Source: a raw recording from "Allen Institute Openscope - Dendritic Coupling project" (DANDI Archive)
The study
Awake, head-fixed mice on a running wheel view Gabor-patch sequences or natural movies, made familiar and later violated, while a dual-beam two-photon mesoscope images two depths of visual cortex at once. It asks whether coupling between apical dendrites and cell bodies depends on how well visual input matches predictions.

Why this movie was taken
One recording of many, not chosen for what it shows. Female mouse 621602 (Rbp4-Cre;Camk2a-tTA;Ai93, 166 days), primary visual cortex; GCaMP6f in layer 5 pyramidal neurons brightens as calcium rises. Left: nominal 19 µm, aimed at apical dendrites; right: nominal 351 µm, aimed at cell bodies. Bright cells can ghost between panels. Visual movies: 'worms' reversed 0.8-9.8 s; 'Touch of Evil' reversed then forward 10.8-19.8 s; 'worms' reversed then forward 20.8-29.8 s; 'flower' forward then reversed 30.8-39.8 s; 'Touch of Evil' forward then reversed from 40.8 s, cut off by the clip end; 1 s blanks between. Running speed 0 cm/s throughout. 160 frames, about 0.27 s apart, 0-42.55 s; each averages 3 raw frames (11.2 Hz). Motion-corrected and denoised by the authors; fixed contrast set separately per panel, gamma 0.7. Scale not recorded; view may be rotated or mirrored.

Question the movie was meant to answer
Does calcium signal change in either plane, where and when, and is any change related between planes or to forward, reversed or blank periods?

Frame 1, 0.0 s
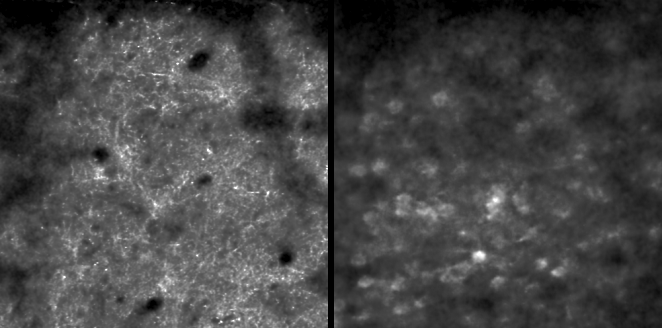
Layer 5 pyramidal neurons of primary visual cortex are being sampled at two levels in a stationary, awake mouse, just before the first reversed movie. From other work, their basal dendrites and somata receive much of the local and feedforward input, while apical tufts in layer 1 receive much of the feedback from higher areas. Back-propagating spikes and dendritic calcium spikes can link the two compartments, and the experiment asks whether that coupling changes when familiar input is violated.

In the superficial plane, tuft branches form a dense mesh of fine processes and bright puncta, some possibly spines or branches crossing the plane. Blood vessels leave unlabelled holes where they dive into cortex, and broad shadows where surface vessels probably block light. In the deep plane, many somata appear as rings, because GCaMP6f is largely excluded from the nucleus. One soma is compact, filled and far brighter than its neighbours; it may be firing, have high resting calcium, or express excess indicator.

A single frame gives only a baseline: brightness mixes calcium with expression and focus, so activity must be judged from change. No branch can be traced to its soma here, so any matched signals would not by themselves prove they share a cell.

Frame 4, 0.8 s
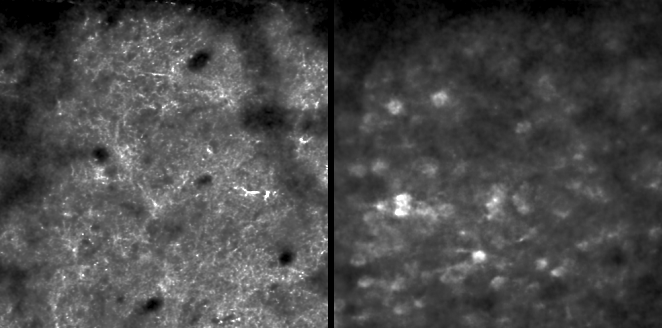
A few layer 5 neurons probably fire before the first movie starts, so calcium enters their somata and GCaMP6f brightens. Little changes by 0.3 s, but by 0.5 s two touching somata flare together with a small structure beside them, and they stay bright at 0.8 s. Two separate somata farther up rise more modestly, and both planes brighten faintly and diffusely at the same time. Most other somata change little, including the very bright compact one, whose steadiness favours high resting calcium or indicator level over a fresh burst.

In the tuft plane, a process at the edge of the field flashes at 0.5 s, but the main branched segment is still at baseline then. It lights up only at 0.8 s, with a second short branch. Most of the mesh changes little, so calcium enters selected branches, through local dendritic spikes or back-propagating spikes.

The near-coincidence fits coupling but cannot show it. The somatic rises begin before movie onset, so they cannot be responses to the reversed movie; they are probably spontaneous or left over from earlier input. The main tuft branch first brightens in the frame that begins at onset, about 0.3 s after the somata, so it probably belongs to the same episode, though an early visual contribution to the branch cannot be excluded.

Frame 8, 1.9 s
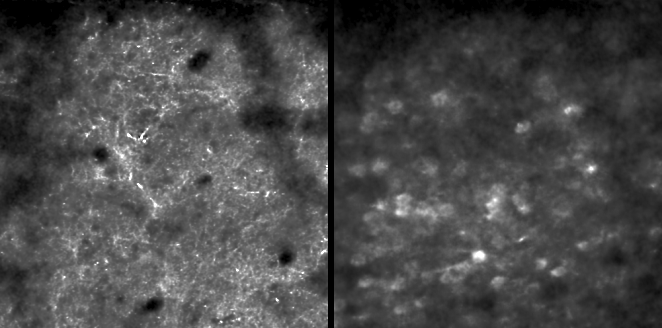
Different layer 5 neurons become active one after another as the reversed movie begins, while cells active earlier clear their calcium. The touching pair of somata stays bright at 1.1 s, then dims through 1.9 s, a decay plausible for GCaMP6f after firing has slowed or stopped. One lower soma rises at 1.1-1.3 s and is fading by 1.9 s, and an upper one brightens by 1.3 s. Another begins at 1.6 s, and a further soma flares at 1.9 s.

The tuft branches active earlier also fade. At 1.9 s a forked segment and nearby stretches of dendrite light up almost together, though one stretch was already slightly brighter at 1.3 s. Their shared timing suggests one tuft with widespread calcium entry, perhaps a dendritic spike or back-propagating spikes, though several cells could contribute.

The 1.9 s rises coincide across planes, but no shared cell can be identified. They follow movie onset by about a second, so movie content or spontaneous activity could drive them; one presentation cannot separate these.

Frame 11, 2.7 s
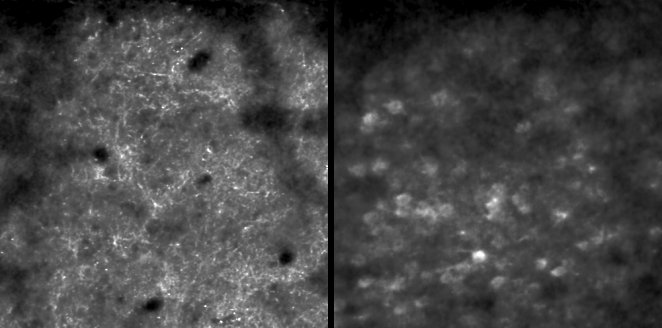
Layer 5 activity passes to new cells as the reversed movie continues, while the tuft event of 1.9 s ends. The forked branch and its neighbouring stretches are still bright at 2.1 s, mostly faded by 2.4 s and near the level of the surrounding mesh by 2.7 s. Their joint decline supports a single shared event, though several cells remain possible. A small, bright soma active at 1.9 s holds through 2.1 s and dims more gradually: at 2.4 s it keeps about two-thirds of its rise, the tuft branches under a third. In other recordings from V1 layer 5 neurons, calcium signals also rise and decay more slowly in the soma than in the dendrites (PMC6974354).

In the deep plane, two somata far apart both begin rising at 2.1 s and peak near 2.4 s. One is clearly fading by 2.7 s, probably after a brief burst; the other dims more slowly, so it may have fired for longer. No comparably strong tuft signal accompanies them; their tufts may lie outside this plane or have stayed quiet. So few cells take part that a response of the whole population is unlikely, and the shared timing of these two could be common input or chance.

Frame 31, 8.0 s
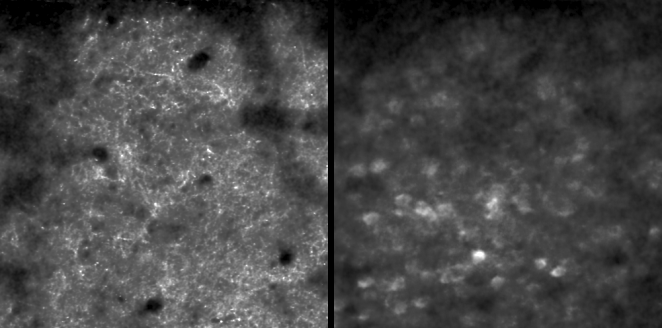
One layer 5 neuron climbs slowly and then probably fires a burst during the reversed movie, while most of its neighbours stay near their earlier calcium levels. Its soma, at the edge of the labelled group, creeps up from about 3.5 to 5.9 s, rises steeply to a peak at 6.7 s, keeps just over half of that rise at 7.2 s and about a third at 8.0 s. The peak, lasting under a second, fits a burst followed by GCaMP6f decay; the slow climb before it may be low-rate firing, or a slow fluctuation left by the denoising.

Other cells also act in their own time. The upper soma still bright at 2.7 s and another across the field are mostly dim by 3.5 s. A soma near the opposite edge is bright at 5.4-5.6 s but largely faded by 6.2 s, and one of two neighbouring lower somata steps up at 5.6 s and stays a little brighter afterwards. The compact bright soma remains steady, again favouring high baseline fluorescence.

The tuft mesh shows only small local changes, with no strong rise matching these somata. Their tufts may lie outside this plane, or somatic firing may have engaged them weakly. The movie runs throughout, yet these cells differ in timing, so no shared response to it is evident.

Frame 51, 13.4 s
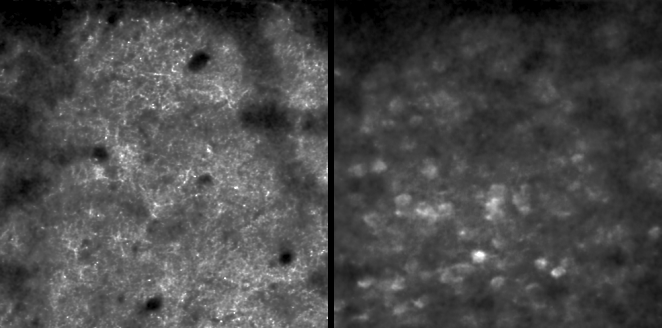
Layer 5 activity stays sparse as the first reversed movie ends, the blank passes and the next reversed movie begins. Neither the tuft mesh nor the somata brighten or dim together at these transitions, so no population-wide onset or offset response is evident.

In the deep plane, the soma at the edge of the labelled group that was active near 6.7 s loses its remaining signal, returning to its starting level by about 11 s, as expected once firing has stopped. No other soma flares strongly; a ring-shaped soma at the top of the central cluster changes in outline, but its brightness shifts little. Near 13.1 s the deep plane brightens faintly over about a third of its area and the tuft mesh slightly with it, then both settle by about 13.6 s. This comes more than 2 s after movie onset, and its diffuse spread suggests a weak shared change in many fine processes more than firing in particular cells.

Fine texture in both planes changes slowly, but it does not accumulate over the recording, so residual noise from denoising explains it better than a steady shift of focus.

No brief, branch-wide calcium event like that at 1.9 s is apparent, and nothing here demonstrates coupling.

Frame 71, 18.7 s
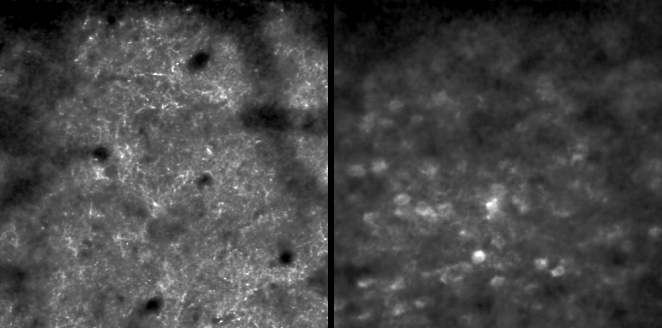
A few layer 5 neurons and tuft branches show brief calcium rises while the rest of the population stays near baseline. A lower soma brightens at 15.3 s and is nearly dim again by 16.1 s. At 16.1 s, several short tuft segments beside a small vessel and near an upper branch light up together, as does a small structure in the deep plane; all have dimmed by 16.9 s. The strongest event follows: one soma in the central cluster flares at 17.7 s and is brightest at 17.9 s, probably from a burst of spikes. It has largely cleared by 18.7 s, as expected for GCaMP6f once firing stops.

That flare comes more than 1.5 s after the tuft event, too late for one spike travelling between the compartments, and no comparable tuft rise accompanies it. The parent tuft may lie outside this plane or have been weakly engaged: in other V1 recordings, about 40% of somatic calcium events fade before reaching the apical tuft (PMC6974354). If the two directions share this period equally, the 16.1 and 17.9 s events fall in the forward half, but one presentation cannot link them to direction.

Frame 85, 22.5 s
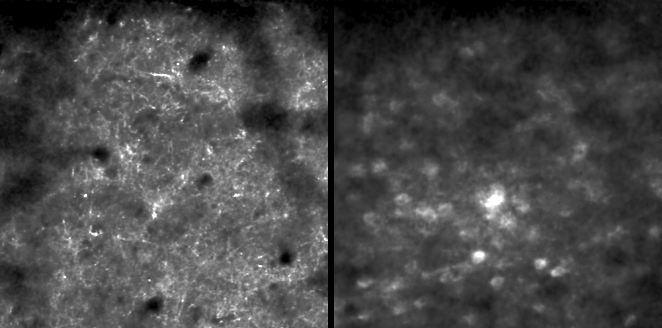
Layer 5 activity becomes stronger and involves several cells, first in the blank and then after the second reversed 'worms' movie begins. In the blank, a lower soma peaks at 20.1 s as a short upper tuft branch starts to rise; by 20.3-20.6 s that branch is bright, and a lower branch beside a vessel and three scattered somata also light up. All of this begins in the blank, so 'worms' cannot have triggered it; spontaneous firing or a response to the previous movie's offset could.

The lower branch is still bright at 21.1 s, joined by segments near another vessel. In that frame a different lower soma and the core of the central cluster rise, peaking near 21.4 s, and an upper soma peaks at 21.7 s. By 21.9 s most tuft branches have dimmed, while the lower soma fades more slowly. These rises follow 'worms' onset by about 0.3-0.9 s, so the movie could have driven them.

By 22.2-22.5 s the central cluster flares again, more strongly, with a neighbouring soma, and several separate tuft segments brighten. This is the clearest joint rise so far, probably from bursts in several cells. One tuft rise lies at the cluster's matching position, so some bleed-through is possible, although its thin shape suggests real dendrite. Shared input or coupling could explain the timing.

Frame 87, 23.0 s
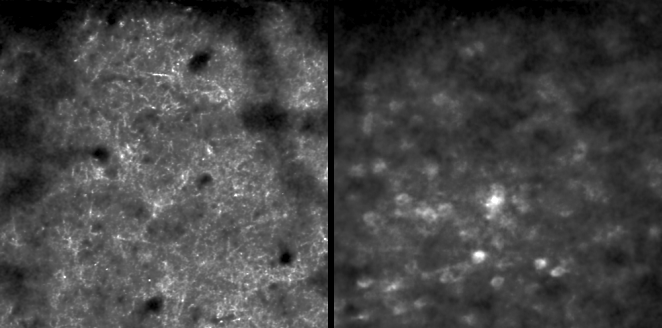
The layer 5 neurons that flared at 22.5 s are now clearing calcium, and no comparable new burst replaces them. The central cluster dims at 22.7 s and again by 23.0 s, as does the neighbouring soma below it. A smaller bright core persists in the cluster, so one cell there probably took in more calcium, is still firing, or has a higher baseline. The decline over half a second fits GCaMP6f decay after a brief burst.

Most tuft segments lose their signal somewhat sooner: the hooked lower branch and several short stretches keep about half of their rise or less at 22.7 s and about a seventh at 23.0 s, whereas the somata keep roughly half to three-quarters and then a quarter to two-fifths. The long upper branch and one short segment are exceptions, peaking or holding at 22.7 s before they fade. The tuft signal at the cluster's matching position weakens while the cluster is still bright, which argues weakly against simple bleed-through. The two planes therefore share a brief event, but common input remains as plausible as coupling within one cell. Reversed 'worms' continues throughout, so the movie's presence alone does not sustain this activity.

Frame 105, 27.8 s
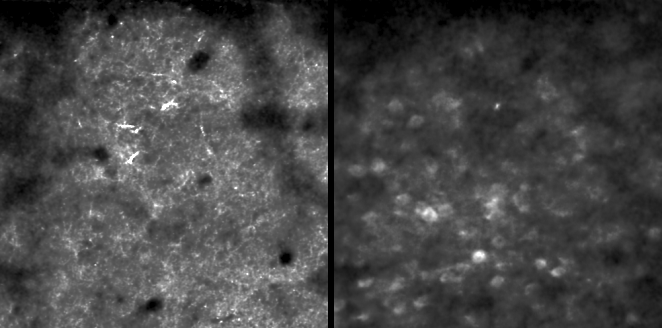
Layer 5 activity moves from brief bursts in scattered somata to a strong event in the tufts. While the central cluster clears its calcium, a soma at the edge of the field peaks at 24.3 s and an upper one at 24.6 s, when a hooked tuft branch also lights up; both somata have largely dimmed by 25.4 s, the branch only by about half. A soma in the neighbouring group is much brighter from 25.2 s, holds until 26.0 s, fades partly and flares again at 27.3 s, so it probably fires in two bouts.

Several separate tuft branches, quiet at 27.3 s, begin to rise at 27.6 s and are bright together at 27.8 s, while that soma fades. One tuft with widespread calcium entry, perhaps from a dendritic spike, could explain this, as could several cells. The soma's second flare leads the tufts by about 0.3 s, but nothing links them. No soma clearly brightens in step with the branches by 27.8 s, so the parent somata may be unsampled, weakly active or slower to show it. A tiny deep-plane spot matches the position of one very bright branch, so it is probably bleed-through. If directions share the period equally, this is the forward half, but the soma's first rise began slightly before the switch.

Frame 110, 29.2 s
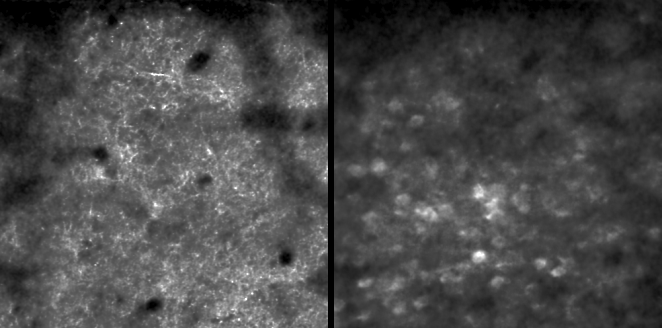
The layer 5 tuft event spreads to another branch, ends, and gives way to new activity in other cells. The branches that lit at 27.8 s stay bright at 28.1 s, when a thin process beside them flares and one upper soma and a fainter patch across the deep plane also brighten. That soma is only just above baseline at 27.8 s, so its rise follows the branches by about 0.3 s. The slower somatic calcium signal could explain the lag, as could a different cell firing.

Most of these signals start to fall at 28.4 s and are near baseline by 28.9 s. The tiny deep-plane spot fades with its matching branch, which supports bleed-through. At 28.9 s a soma at the edge of the central cluster begins to rise, then flares at 29.2 s, probably from a burst, as a long upper tuft branch brightens modestly and the deep plane brightens faintly over about a quarter of its area. The movie is still running, so this is not an offset response, and the near-coincidence does not show a shared cell.

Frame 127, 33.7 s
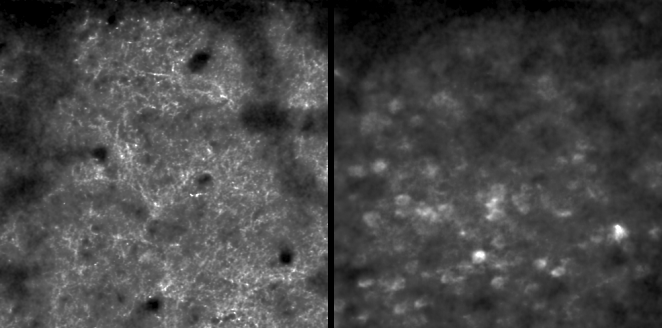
Sparse episodes of layer 5 activity involve both planes, on a faint background rise. The soma that flared at 29.2 s has cleared most of its calcium by 30.0 s, as expected after a short burst. From about 30.2 s both planes brighten diffusely, over up to half of the deep plane, while an upper soma and one at the field edge peak at 30.5 s. A soma beside the steady compact one is already rising then, and flares at 30.8-31.0 s as scattered short tuft segments brighten. By 31.6 s those segments have faded while the soma is dimmer but still visible, again consistent with faster calcium clearance from thin dendrites. The rise therefore starts in the blank, before 'flower' begins at 30.8 s, although the movie may have added to it.

At 32.6 s several tuft processes near the vessel at the edge of the mesh light up briefly without a clear somatic partner.

A soma near the field edge then begins to rise at 33.2 s and flares at 33.4 s, during forward 'flower', as a short tuft segment beside a small vessel lights up in the same frame. Their positions do not match, which argues against bleed-through, but one shared moment does not establish a shared cell.

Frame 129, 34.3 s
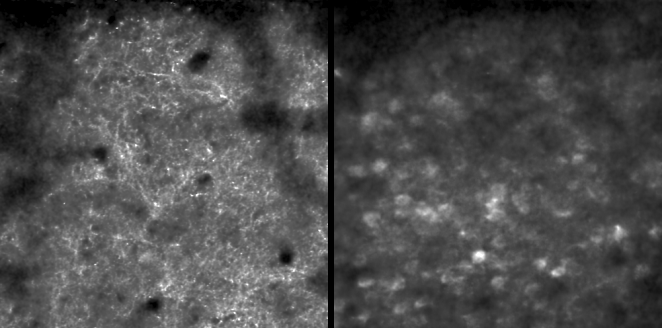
The layer 5 neuron that flared near the field edge is clearing its calcium after what was probably a brief burst. Its soma dims at 34.0 s and again by 34.3 s but stays above its surroundings, a fall over about half a second that fits GCaMP6f decay with little further spiking. The short tuft segment beside the small vessel fades by 34.0 s, then stops falling. Both compartments therefore show a transient with similar timing, but the parallel decay would look the same in two separate cells driven together.

Meanwhile a broader change begins. At 34.3 s the deep plane brightens faintly over about two-thirds of its area, and the tuft mesh rises slightly with it. A soma on the far side of the labelled group brightens modestly in the same frame, probably as part of this. So wide a rise suggests weak calcium entry into many fine processes and out-of-focus cells at once, more than a burst in any single neuron. 'Flower' is still playing, probably forward, with no transition at this moment, so an onset response is unlikely; a feature of the movie or a spontaneous shift in cortical state could drive it.

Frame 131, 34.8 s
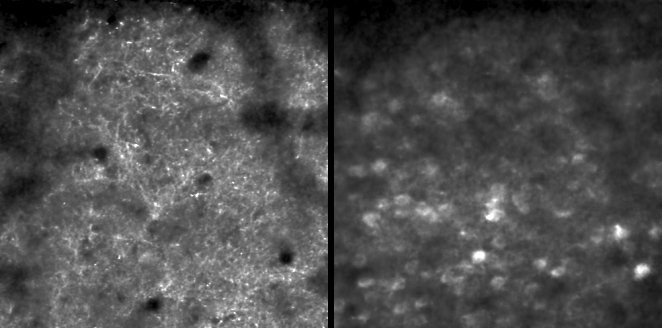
The layer 5 network goes through the broadest calcium rise of the recording so far, on which several stronger bursts stand out. At 34.5-34.8 s more than four-fifths of the deep plane and about a quarter of the tuft plane are clearly brighter, including the tissue between somata. This probably reports many fine dendrites, axons and out-of-focus cells active together. In mouse V1, stimulus-independent neuropil signals are known to vary coherently over at least 200 µm (PMC5519560).

A neuron near the field edge, barely visible at 34.3 s, probably fires a burst: its soma is clearly bright at 34.5 s and brighter still at 34.8 s. A lower cell in the central cluster also rises at 34.5 s and then levels off. The neighbour that flared at 33.4 s brightens a second time, and the short tuft segment beside the small vessel brightens with it again. This repeat makes a shared cell more plausible, although the network-wide rise could have driven both.

Other short upper tuft stretches brighten at 34.5 s and begin to weaken at 34.8 s. No comparable tuft rise lies at the newly flaring soma's matching position, so that flare has no obvious ghost.

If 'flower' divides equally, this precedes its reversal, so the reversal cannot have triggered it.

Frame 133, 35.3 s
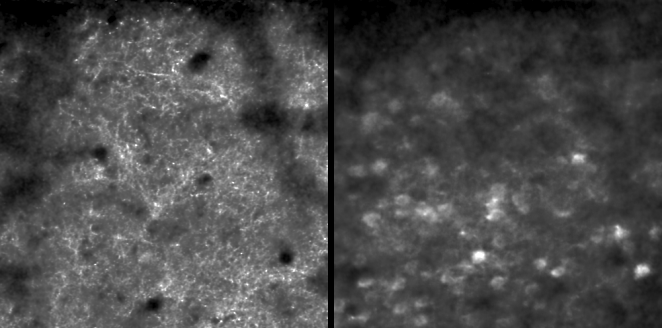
The broad layer 5 rise subsides, and one neuron begins a new calcium rise as several that were active half a second ago start to clear theirs. Across the deep plane the diffuse signal is still widespread at 35.1 s and covers little more than a third by 35.3 s; the tuft mesh settles a little sooner. A soma higher in the labelled group, already faintly visible at 34.8 s, brightens slightly at 35.1 s and clearly by 35.3 s, probably because it has started to fire. The flaring soma near the field edge holds at 35.1 s and dims by 35.3 s, as does the neighbour above it, while the lower cell in the central cluster is already falling at 35.1 s. This suggests that their firing has slowed or stopped.

The short tuft segment beside the small vessel, bright at 34.8 s, has mostly faded by 35.1 s while the soma above the field-edge cell is still at its peak, again a tuft signal ending ahead of a somatic one. No obvious tuft signal matches the newly rising soma, so its apical branches may lie outside this plane or be only weakly engaged.

If directions share the period equally, 'flower' reverses at about 35.3 s. The rise starts before that, so reversal did not trigger it.

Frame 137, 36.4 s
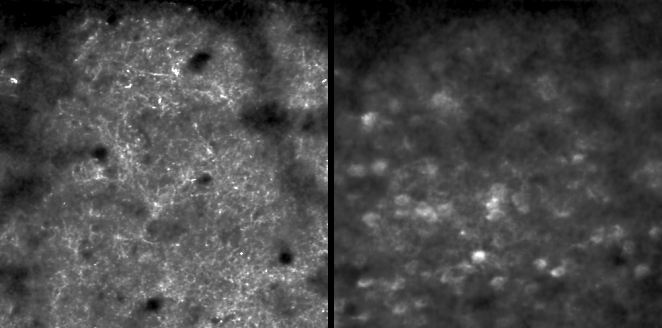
Layer 5 activity changes hands again: the previously active neurons clear their calcium, then several tuft branches and a different soma become active. The soma that rose at 35.3 s is already dimmer at 35.6 s and faint by 35.9 s, so its firing was probably a brief burst. The field-edge soma and the neighbour above it fade more gradually, while a cell beside that neighbour brightens at 35.9-36.1 s and is dimming by 36.4 s.

In the tufts, small segments near opposite edges of the field and beside the upper vessel begin to brighten at 36.1 s. By 36.4 s they are stronger, joined by several short upper branches, just as a soma at the edge of the labelled group flares. No bright tuft segment lies at its matching position, so bleed-through is unlikely. The wide spread suggests several cells, though one large tuft remains possible.

If 'flower' divides equally, this follows reversal by about 0.8 s; a response to it is possible, but one presentation cannot separate that from spontaneous activity.

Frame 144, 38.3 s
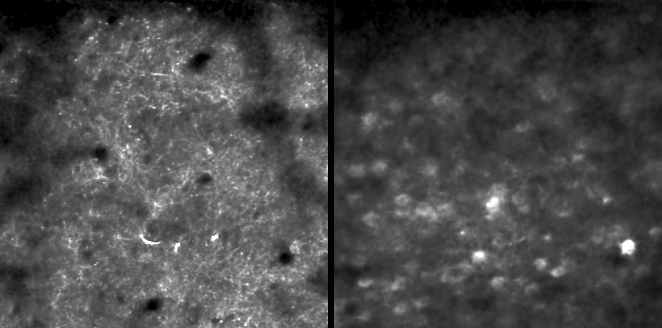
The layer 5 population produces separate events: somatic bursts without a clear tuft partner, then a strong rise in both planes. The tuft segments active at 36.4 s have mostly cleared by 36.9 s, but the edge soma active with them peaks at 36.7 s and still keeps most of its rise at 36.9 s, fading over the next half second; again the somatic signal outlasts the tuft one. A lower soma near the same edge peaks at 36.9 s. A cell in the central cluster then rises at 37.2 s, flares at 37.5 s and dims stepwise through 38.3 s, probably after a burst of spikes; its tuft may lie outside this plane or be weakly engaged.

At 38.0 s a curved tuft branch and two short segments light up together after a faint start at 37.7 s, suggesting one tuft or co-active cells. A soma near the field edge, a dim ring until 37.7 s, flares in the same frame and is brighter still at 38.3 s, while a small structure above it, which started one frame earlier, is already fading. The soma-shaped glow in the tuft plane at that soma's position is probably bleed-through, but the bright branches lie elsewhere and look like real dendrite. Coupling or shared input could explain the coincidence. This is well after the presumed reversal, so an immediate response to it is unlikely.

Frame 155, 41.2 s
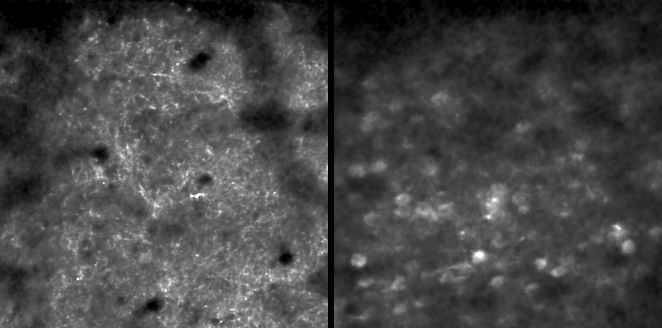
The layer 5 neurons pass through a run of staggered somatic bursts with little tuft activity, until one tuft segment and one soma light up together as 'Touch of Evil' begins. The curved tuft branch and short segments of 38.3 s have mostly faded by 38.8 s, while the field-edge soma clears its calcium more slowly. A soma at the far edge peaks at 39.1 s, the central cluster brightens again, and a lower soma flares at 39.3 s and falls by 40.1 s, probably after brief bursts. No clear tuft rise accompanies these somata.

Early in the blank, one of the two touching somata seen at 0.5 s peaks at 39.9 s, an upper soma peaks at 40.4 s and soon fades, and one at the opposite edge rises and persists; 'flower' offset or spontaneous firing could explain them.

At 40.9 s the tuft segment beside the small vessel and the soma above the field-edge cell begin to rise together, and both peak at 41.2 s. These are the same two structures that brightened together at 33.4 s and 34.5-34.8 s. Their positions do not match, so bleed-through is unlikely, and a third joint event makes a soma and tuft branch of one cell the likeliest reading, though two cells sharing input are not excluded. The rise starts within about 0.4 s of movie onset, so an onset response is possible, but so few structures join that chance remains plausible.

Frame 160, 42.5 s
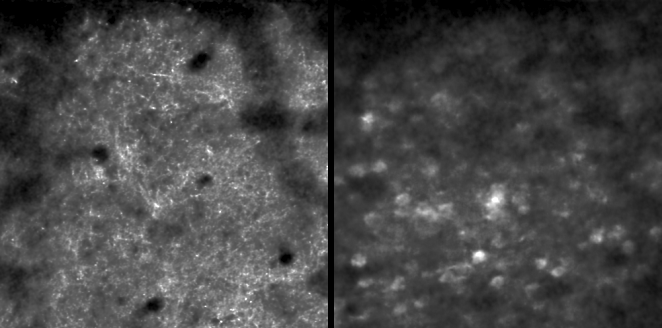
Layer 5 activity again passes from one neuron to the next as forward 'Touch of Evil' plays. The tuft segment beside the small vessel weakens at 41.5 s and is mostly back at mesh level by 41.7 s, as the soma paired with it also fades. The soma at the opposite edge that was active in the blank flares again from 41.7 s, peaks at 42.0 s and has lost more than half of that rise by 42.5 s, probably after a short burst; a faint tuft-plane glow at its matching position is probably bleed-through. An upper soma near the edge rises at 42.3 s and further at 42.5 s, joined by a core of the central cluster and a soma near the opposite field edge. In the tufts, a small segment at the edge of the mesh brightens at 42.3-42.5 s. This segment and the two edge somata were also active close together at 36.1-36.7 s, so they may share input, and the segment could belong to one of them; but the upper soma was also active at 2.4 and 20.6 s without it.

The onset is therefore followed by scattered, staggered activity, not a shared response. Across the clip, many events occur mainly in one plane, but one soma and tuft segment rose together three times, which fits coupling within a cell without proving it. Any effect of direction or blanks remains unresolved.

